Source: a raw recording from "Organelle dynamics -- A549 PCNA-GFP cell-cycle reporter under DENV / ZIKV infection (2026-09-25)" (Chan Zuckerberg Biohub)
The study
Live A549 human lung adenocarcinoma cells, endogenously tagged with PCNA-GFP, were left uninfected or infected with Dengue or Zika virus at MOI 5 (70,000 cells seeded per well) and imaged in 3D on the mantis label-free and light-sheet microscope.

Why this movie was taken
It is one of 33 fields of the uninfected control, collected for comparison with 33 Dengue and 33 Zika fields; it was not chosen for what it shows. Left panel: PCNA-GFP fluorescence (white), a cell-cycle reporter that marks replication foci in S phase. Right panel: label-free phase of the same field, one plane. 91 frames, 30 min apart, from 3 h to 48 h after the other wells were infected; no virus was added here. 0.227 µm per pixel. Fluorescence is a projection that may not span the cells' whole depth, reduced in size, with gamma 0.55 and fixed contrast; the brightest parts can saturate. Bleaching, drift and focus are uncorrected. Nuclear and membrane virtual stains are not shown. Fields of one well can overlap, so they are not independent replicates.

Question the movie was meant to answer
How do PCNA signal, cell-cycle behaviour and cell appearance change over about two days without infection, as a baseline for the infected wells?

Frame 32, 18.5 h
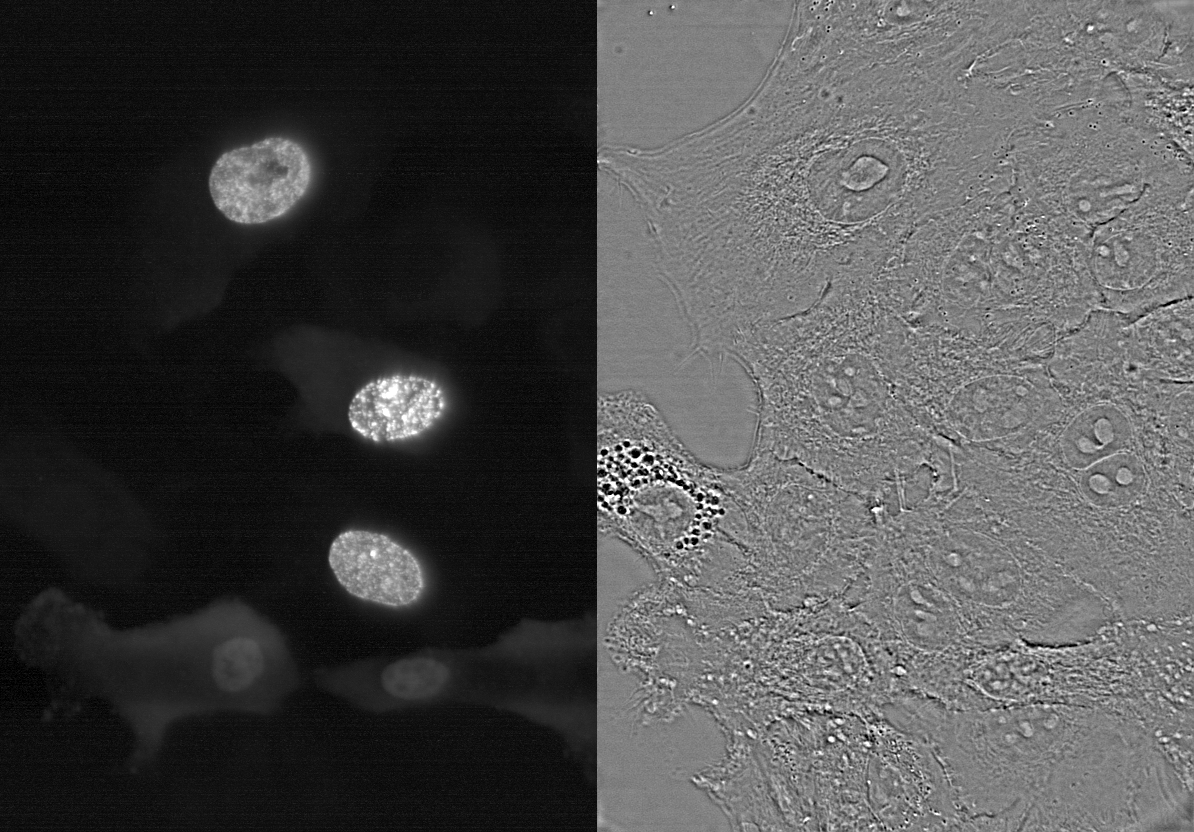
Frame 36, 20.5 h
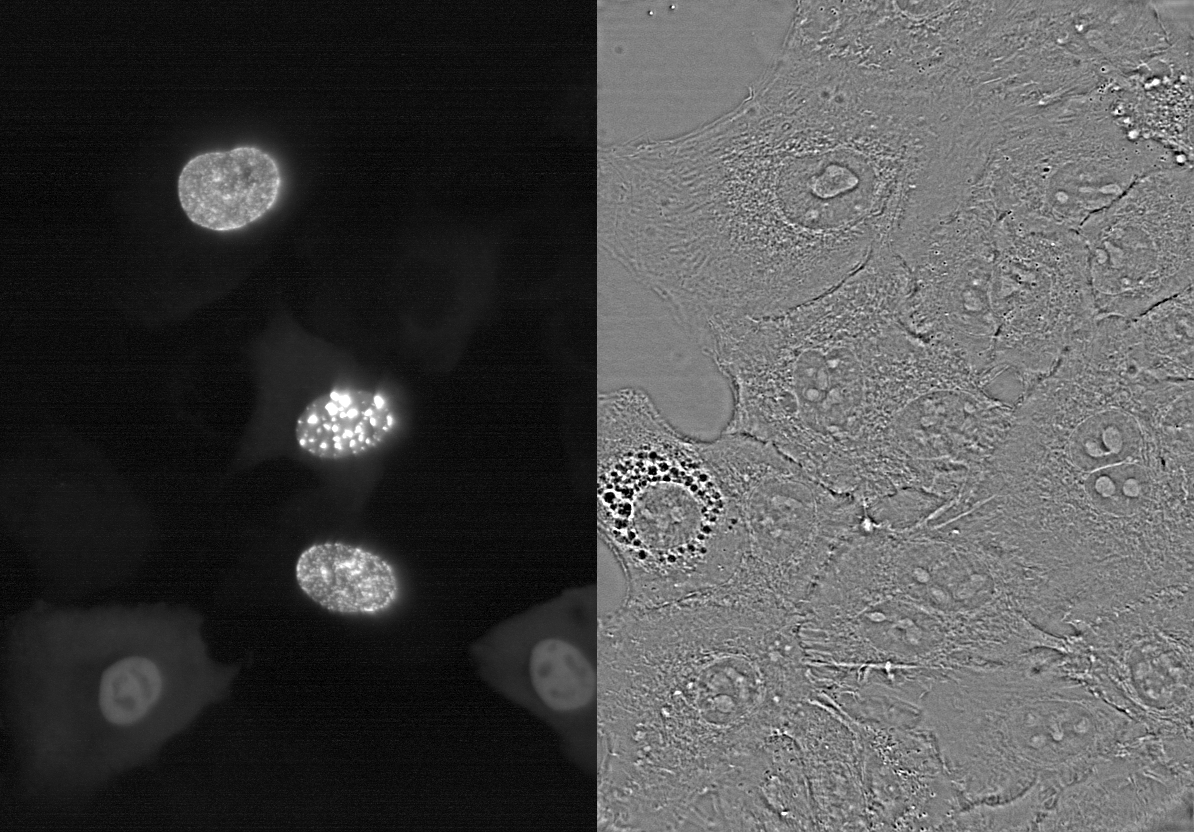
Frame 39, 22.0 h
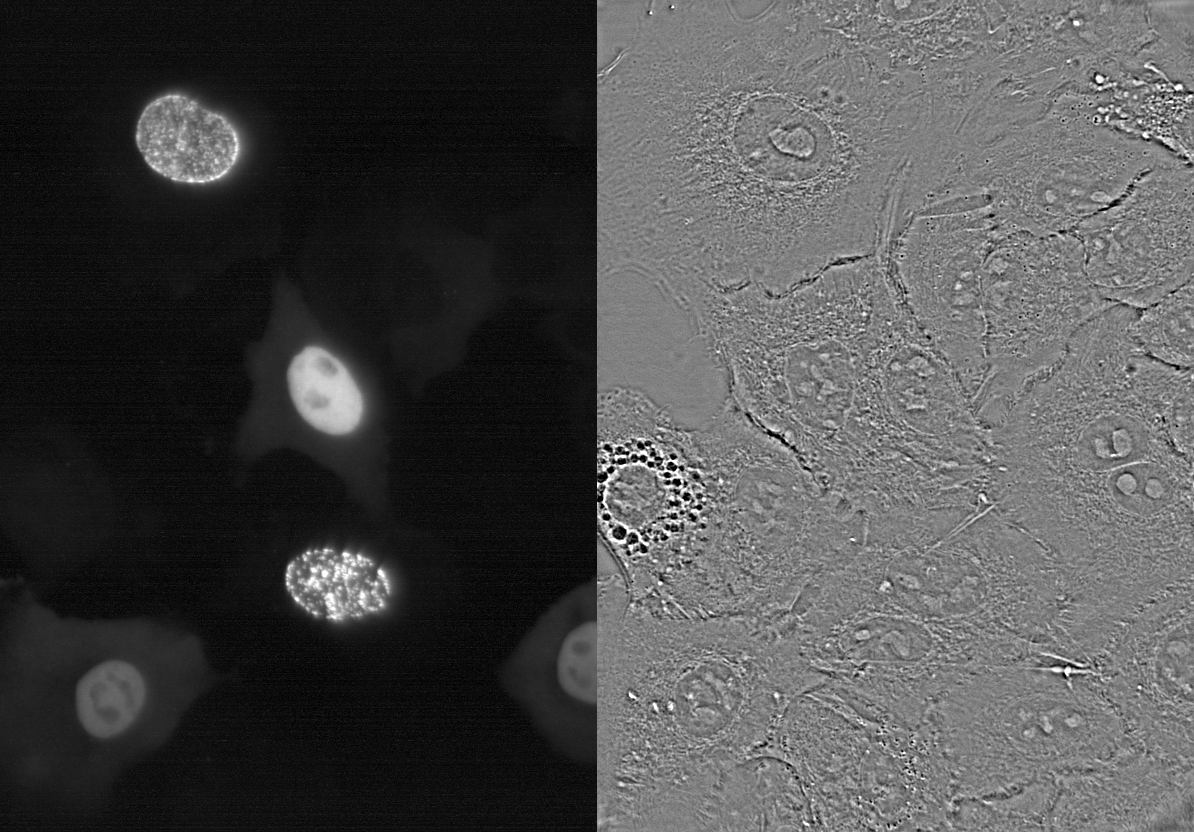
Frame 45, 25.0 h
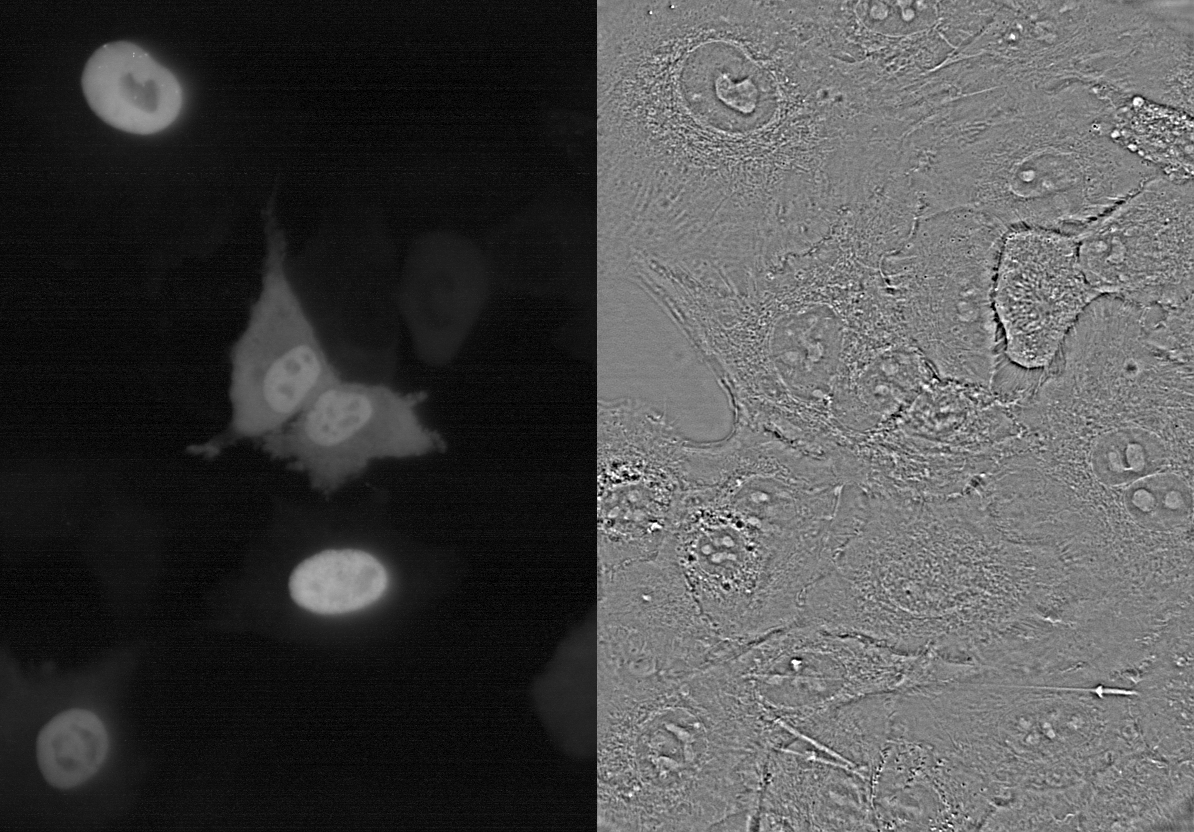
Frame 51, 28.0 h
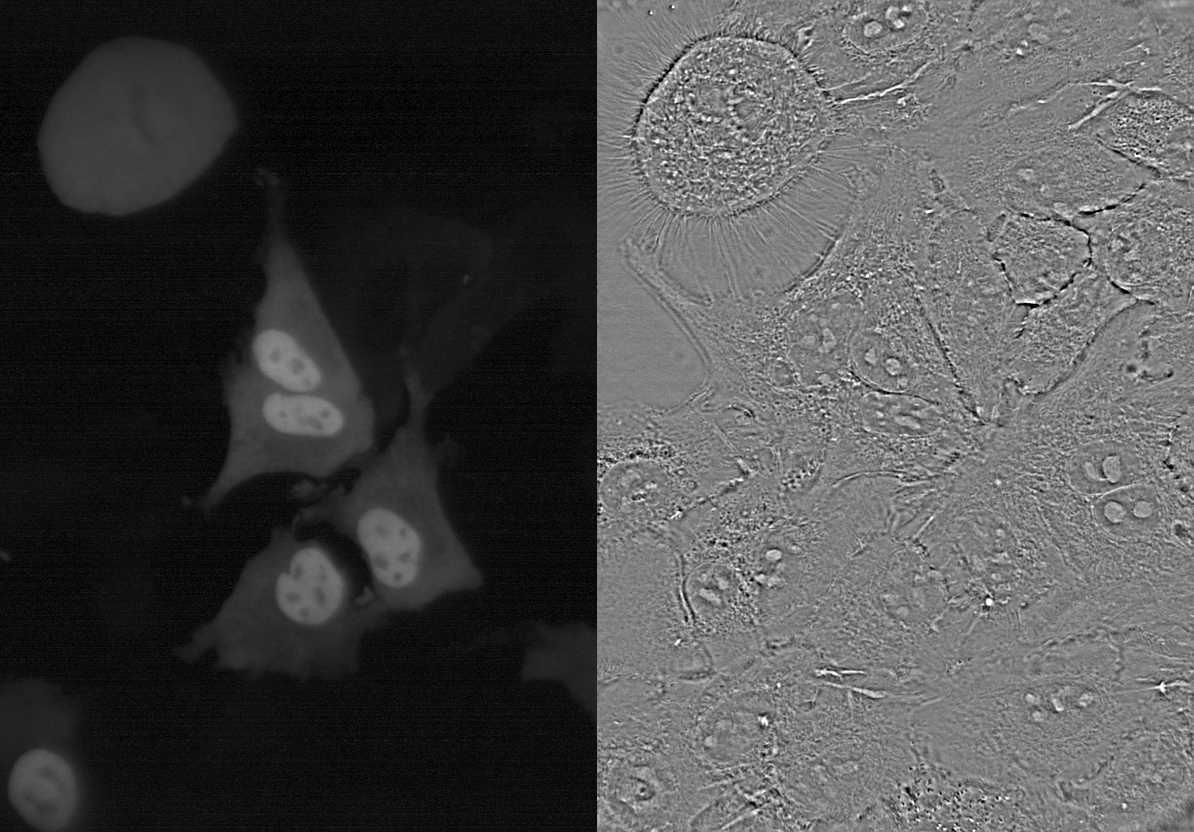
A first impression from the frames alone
Sisters from one mitosis probably differ in G1 length by more than twofold (about 11.5 versus 29 h). Seen: one daughter forms PCNA foci at 29 h. A tagged cell at the right edge stays smooth until 46 h and shows foci at 46.5 h. Its identity as the sister rests on cytoplasm that stayed in view while the nucleus was outside the field. In other work sisters usually resemble each other in cycle timing, so a gap this large is notable. Inference: unequal inheritance of damage, p21 or mitogen signal, or the different neighbourhoods the sisters crawled into, could set it. The late entry also shows that a long pause in a crowded layer can be reversed.

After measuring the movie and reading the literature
Sister cancer cells start copying DNA hours apart
In an uninfected lung cancer culture, 2 of 8 timed divisions gave sister cells that began copying their DNA 17.5 hours or more apart (in one of them the late sister's identity is inferred across a 7-hour absence), while the other 6 gave sisters that started within 2.5 hours of each other.

After dividing, a cell either goes straight on to copy its DNA or waits. Two daughters of one division often choose alike. In this movie one division almost certainly ended otherwise. One test could not be run: the late daughter's nucleus cannot be followed outside the field, so its identity is inferred.

The large lower cell is round at 17.0 h and two cells at 17.5 h. The left daughter shows the PCNA foci of DNA replication at 29.0 h, about 11.5 h after birth. The right daughter slides over the right edge with a smooth nucleus. From about 24.5 to 31.5 h only cytoplasm is in view, and then a smooth nucleus returns at the same edge. Foci are clear at 46.5 h, 29 h after birth.

Its cytoplasm meets the edge in every frame, with at least 80 rows of contact. Against this, the visible part is small near 26.5 h, its brightness varies about twofold, and the nucleus returns brighter than it left. A cycle hidden beyond the edge is very unlikely: the absence lasted about 7 h, against S phases of about 14 to 18 h in cells of these movies.

In field 0151 of the same well another cell divides at 9.0 h. One daughter, in view throughout, forms foci at 22.5 h; the other stays smooth whenever seen, to 48 h. So 2 of 8 timed pairs were strongly unequal. The other 6 differed by 0 to 2.5 h. Two more main-movie pairs had not entered by the end. Further pairs in 0050 and 0341 look out of step but were not timed, so 2 of 8 is no rate.

The cause is untested. Spontaneous quiescence entered by one sister is a good candidate: about 21% of A549 cells lower CDK2 activity after mitosis through p21 (PMC11876327), and 9 of 64 RPE1 divisions gave one arrested and one cycling sister (PMC5364389). But quiescent cells are reported to lose PCNA (PMC5464964), and the late daughter's nuclear PCNA stayed level and was about twice its early sister's. A long G1 of chance length, or an effect of neighbours, remains open; density was not measured.

The projection or display could shift an onset by a frame or so, not by 17 h. The first reader's timing holds; the proposed causes do not follow from it. What is left as new is a few A549 sister timings from one well, a case of a known kind. The record reports nothing on it.

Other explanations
1. Right-edge cell is an unrelated tagged immigrant: about 7%; the higher nuclear signal on return and the thin contact in frame 48 allow it, the unbroken contact speaks against. The 0151 pair would still stand. 2. Hidden S phase and mitosis outside the field: <2%. 3. Late foci are repair, not replication: about 3%; they fill the nucleus around dark nucleoli and persist over four frames, as early S does in other cells. 4. Local crowding or neighbourhood: about 20%, untested; neighbours surround the right cell in phase, density not counted, and the left sister leaves the field. 5. Broad, chance G1 timing without a separate arrested state: about 30%; supported by untimed pairs in 0050 and 0341 that seem out of step by intermediate amounts. 6. Projection, focus, bleaching or display: the projection may miss depth and the display is gamma-compressed, so the first faint foci could be missed by a frame or so; it cannot hide foci for 17 h, since neighbours show sharp foci in the same frames and the smooth nucleus has sharp nucleoli. No averaging over cells or time is involved. The field crop is what creates the identity gap.

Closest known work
Nearest: PMC5364389 (opened, passages): RPE1, PCNA and p21 reporters; sister G1 lengths correlate R=0.53; both cycle 45/64, both arrest 10/64, one arrests 9/64; arrest = G1 >10 h. Same event class, different cell line. PMC11876327 (opened, passages): A549 with mRuby-PCNA and CDK2 sensor; about 21% drop CDK2 activity after mitosis, p21-dependent; prolonged G0/G1 is described and the paper says such cells re-enter. Same line; no sister comparison in the passages read. PMC5464964 (opened, passages): RPE1 endogenous PCNA; 68% of sisters had distinct cyclin D1 kinetics and differed in G1 length. PMC8703172 (not opened, abstract): spontaneous G0 of varying length in prostate cancer cells. PMC6299096 (not opened, abstract): colon cancer sister fates similar, not from proximity. PMC5533606 (tried, not in the open collection). Left as new: only the measured A549 sister timings, 2 unequal of 8 timed pairs in one well.

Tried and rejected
Phase-image cross-correlation to find an overlapping field: the positive control failed at 3 of 4 time points, so its null does not count; by eye no opened field shows the same cells. Constant cytoplasm brightness as proof of identity: dropped, because it varies about twofold. Low PCNA as a sign of quiescence in the late sister: came out against. A link to large mothers with dim daughters: dropped as post hoc, and the large top cell's daughters neither entered. Crowding was only inspected in phase. Texture index separates visible S nuclei (mostly 0.16-0.4) from smooth ones (0.05-0.09) but rises only slowly at first onset (0.084-0.087). Dengue and Zika fields were not opened.

